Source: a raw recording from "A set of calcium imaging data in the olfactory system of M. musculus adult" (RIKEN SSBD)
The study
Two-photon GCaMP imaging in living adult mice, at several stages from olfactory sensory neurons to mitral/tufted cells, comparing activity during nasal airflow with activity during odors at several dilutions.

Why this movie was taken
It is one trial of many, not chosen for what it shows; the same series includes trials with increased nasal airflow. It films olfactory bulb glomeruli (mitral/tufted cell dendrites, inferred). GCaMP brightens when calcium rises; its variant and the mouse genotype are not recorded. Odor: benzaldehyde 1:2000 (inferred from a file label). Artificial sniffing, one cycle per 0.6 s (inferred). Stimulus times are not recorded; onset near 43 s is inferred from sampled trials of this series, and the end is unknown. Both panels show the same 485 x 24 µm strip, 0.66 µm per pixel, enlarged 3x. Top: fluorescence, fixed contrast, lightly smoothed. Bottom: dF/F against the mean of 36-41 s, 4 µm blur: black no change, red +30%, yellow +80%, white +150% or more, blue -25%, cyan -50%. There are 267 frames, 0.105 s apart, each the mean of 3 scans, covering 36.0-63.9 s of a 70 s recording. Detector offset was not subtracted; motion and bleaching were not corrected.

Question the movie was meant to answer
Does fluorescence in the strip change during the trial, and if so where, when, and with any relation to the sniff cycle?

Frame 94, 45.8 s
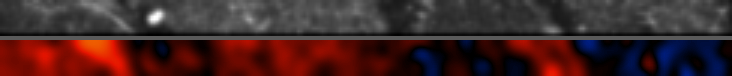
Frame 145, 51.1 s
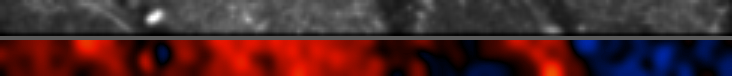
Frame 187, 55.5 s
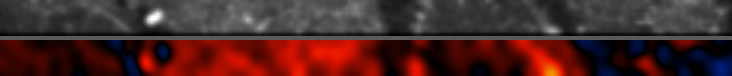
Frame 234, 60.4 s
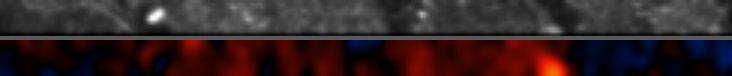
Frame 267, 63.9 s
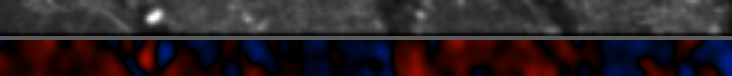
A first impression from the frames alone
Odor delays one airflow-driven stretch within the sniff, and the delay shrinks only slowly afterwards. My notes measured the two stretches cresting within about 0.01 s of each other before odor, about 0.1 s apart during it, a little under 0.1 s apart near 60 s and about 0.05 s apart at the end. The lag thus outlives most of the calcium gain. A later odor-driven input added to the airflow-driven one could cause this, as could lingering odor, altered inhibition or slower clearance at high calcium. The slow recovery is not explained by gain alone. If timing is real, sniff phase could signal odor in a glomerulus that also senses air. The shift is about one frame, so it rests on fitting many cycles.

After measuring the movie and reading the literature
Odor puts two air-paced glomeruli out of step
In one odor trial in a living mouse, two olfactory bulb spots that pulse together with each puff of air moved about a tenth of a second apart during odor and were still partly out of step when filming stopped about eight seconds after the response fell, whereas raising airflow alone in the same field barely changed their timing.

First, what cannot be tested: there is one odor trial, no sniff recording, no unbinned scans and no second odor trial. The period before odor does not fix the pump clock well enough to say which stretch carries the lag afterwards.

What is seen: two stretches of glomerular layer brighten once per artificial sniff, nearly in unison. During odor the one beside the bright body falls behind the far one. The lag is 0.011 s before odor, 0.077 and 0.114 s during it, and 0.087 then 0.064 s afterwards. All four changes from baseline exclude zero. In separate two-cycle windows the lag exceeds 0.03 s in 1 of 6 before odor, 8 of 8 during and 6 of 6 after; in the airflow trial, 2 of 6, 3 of 8 and 0 of 6. Relative lag does not depend on the clock chosen.

Could processing make it? Both stretches share the same 3-scan averaging, gamma and 8-bit steps; simulated zero-lag signals passed through these give 0.002 s or less on average. Fast lateral motion is tiny and nothing clips. A focus change is not excluded.

It is unlikely to be slow calcium clearance. Trough and steepest rise shift with the crest, and airflow of similar gain changes the relative lag by only 0.012-0.014 s. The theoretical bound alone would not suffice for a very fast sensor, and airflow does delay this stretch by 0.026 s, so clearance may contribute a little. The best account is a later odor-driven input added to the airflow-driven rhythm, trailing it by about 0.165 s. That cause is inferred; circuit re-timing would look the same.

After odor, about half the lag change remains at 60-64 s, when the brightness gain is near a tenth. Whether it is truly shrinking is less certain, as the last two intervals overlap. With the common clock, the excited stretch is 0.025-0.028 s late and the far one 0.048 then 0.028 s early, but a 0.002 Hz change of clock can assign the last value wholly to either. At 56.3-60 s the far stretch is early for every clock tried. It was also briefly delayed early in odor, and after airflow the near stretch ran 0.022 s early, so after-effects are not simple. Lingering odor, noted after odor in an artificial-inhalation study, and outlasting inhibition both remain open.

Odor-evoked sniff-phase shifts are known: the nearest paper opened, PMC7378796, reports advances in putative mitral cells. The probable source, on phase coding of odor identity, could not be opened. What is left is persistence of a relative lag beyond most of the gain, in one trial.

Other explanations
- Slower GCaMP clearance at high calcium: with one decay constant, extra lag is at most 0.043 s for tau 0.2 s and 0.073 s for 0.1 s, but 0.104 s for 0.05 s. The variant is unknown, so the bound alone does not exclude it. The airflow trial, which carries the same indicator and similar gain, moves B only 0.026 s, and onsets shift in odor. 0.05 as main cause; 0.02-0.03 s may come from it, because B's airflow shift excludes zero [0.013,0.037].
- Pump jitter: moves both stretches together, cannot make the relative lag (0.02). It could misassign the after-effect to B or R (about 0.4).
- Motion, focus or neuropil mixing: lateral motion is small and the lag uniform across B. A z shift is not excluded, since the middle stretch brightens after 55 s. 0.06.
- Lingering odor alone for the after-effect: 0.3. It does not predict R early unless trace odor inhibits R.
- Inhibition outlasting odor: 0.3. Against: after airflow R is dimmer still (0.171 vs 0.205) without a phase change.

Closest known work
Nearest opened: PMC7378796. Same: odor-evoked sniff-phase shifts in mitral/tufted cells. Differs: putative mitral cells ADVANCE about 60 ms (268.6 to 206.7 ms) when excited and tufted cells barely shift; here an excited glomerulus is delayed about 100 ms against both the clock and a neighbour. Left as possibly new: the shift outlasting most of the calcium gain.
- PMC6597857 (opened, passages): artificial inhalation, mitral/tufted imaging; small post-odor transients put down to incomplete clearance. No phase tracking after odor in the passages read.
- PMC8691435 (opened, passages): honey bee, mechanical and odor responses superpose; no sniff rhythm.
- PMC3610170 (opened, passages): glomerular responses built from sniff-triggered transients; offset effects from sniff bursts, unlikely with a steady artificial rhythm.
- PMC12506969 (opened, passages): airflow sensing in the bulb; cites Iwata.
- PMC8059884 (abstract only): diverse latency of inhalation-linked glutamate input.
- Iwata et al. 2017 (no PMC id, not opened): probable source.

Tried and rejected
Measurements against my reading:
- Clock test: post-odor split between B and R not fixed. My earlier statement that most of the lag is R running early is narrowed to 'possible'.
- R is first DELAYED, +0.034 [0.019,0.049] s at 45-50 s (6/6 blocks), against a simple steady advance.
- Airflow also delays B by 0.026 [0.013,0.037] s, and its steepest-rise lag goes from 0.025 to 0.048 and 0.055 s, so a small part of the odor shift is not odor-specific.
- After airflow B is EARLY at 56.3-60 s, -0.022 [-0.045,-0.005] s (10/10 blocks), so an after-effect of a kind also follows airflow, with opposite sign.
- Clearance bound fails if tau is 0.05 s.
- Lag already rises slightly just before and at onset in windows that straddle it; these cannot date its start.
Tried without use: left and middle stretches as a clock (rhythm too weak); bright body as a motion clock; separate periods per stretch (1.6604 vs 1.6658 Hz, drifting with phase).
Cannot be run: recorded sniff signal, repeat odor trials, dilutions, unbinned scans.

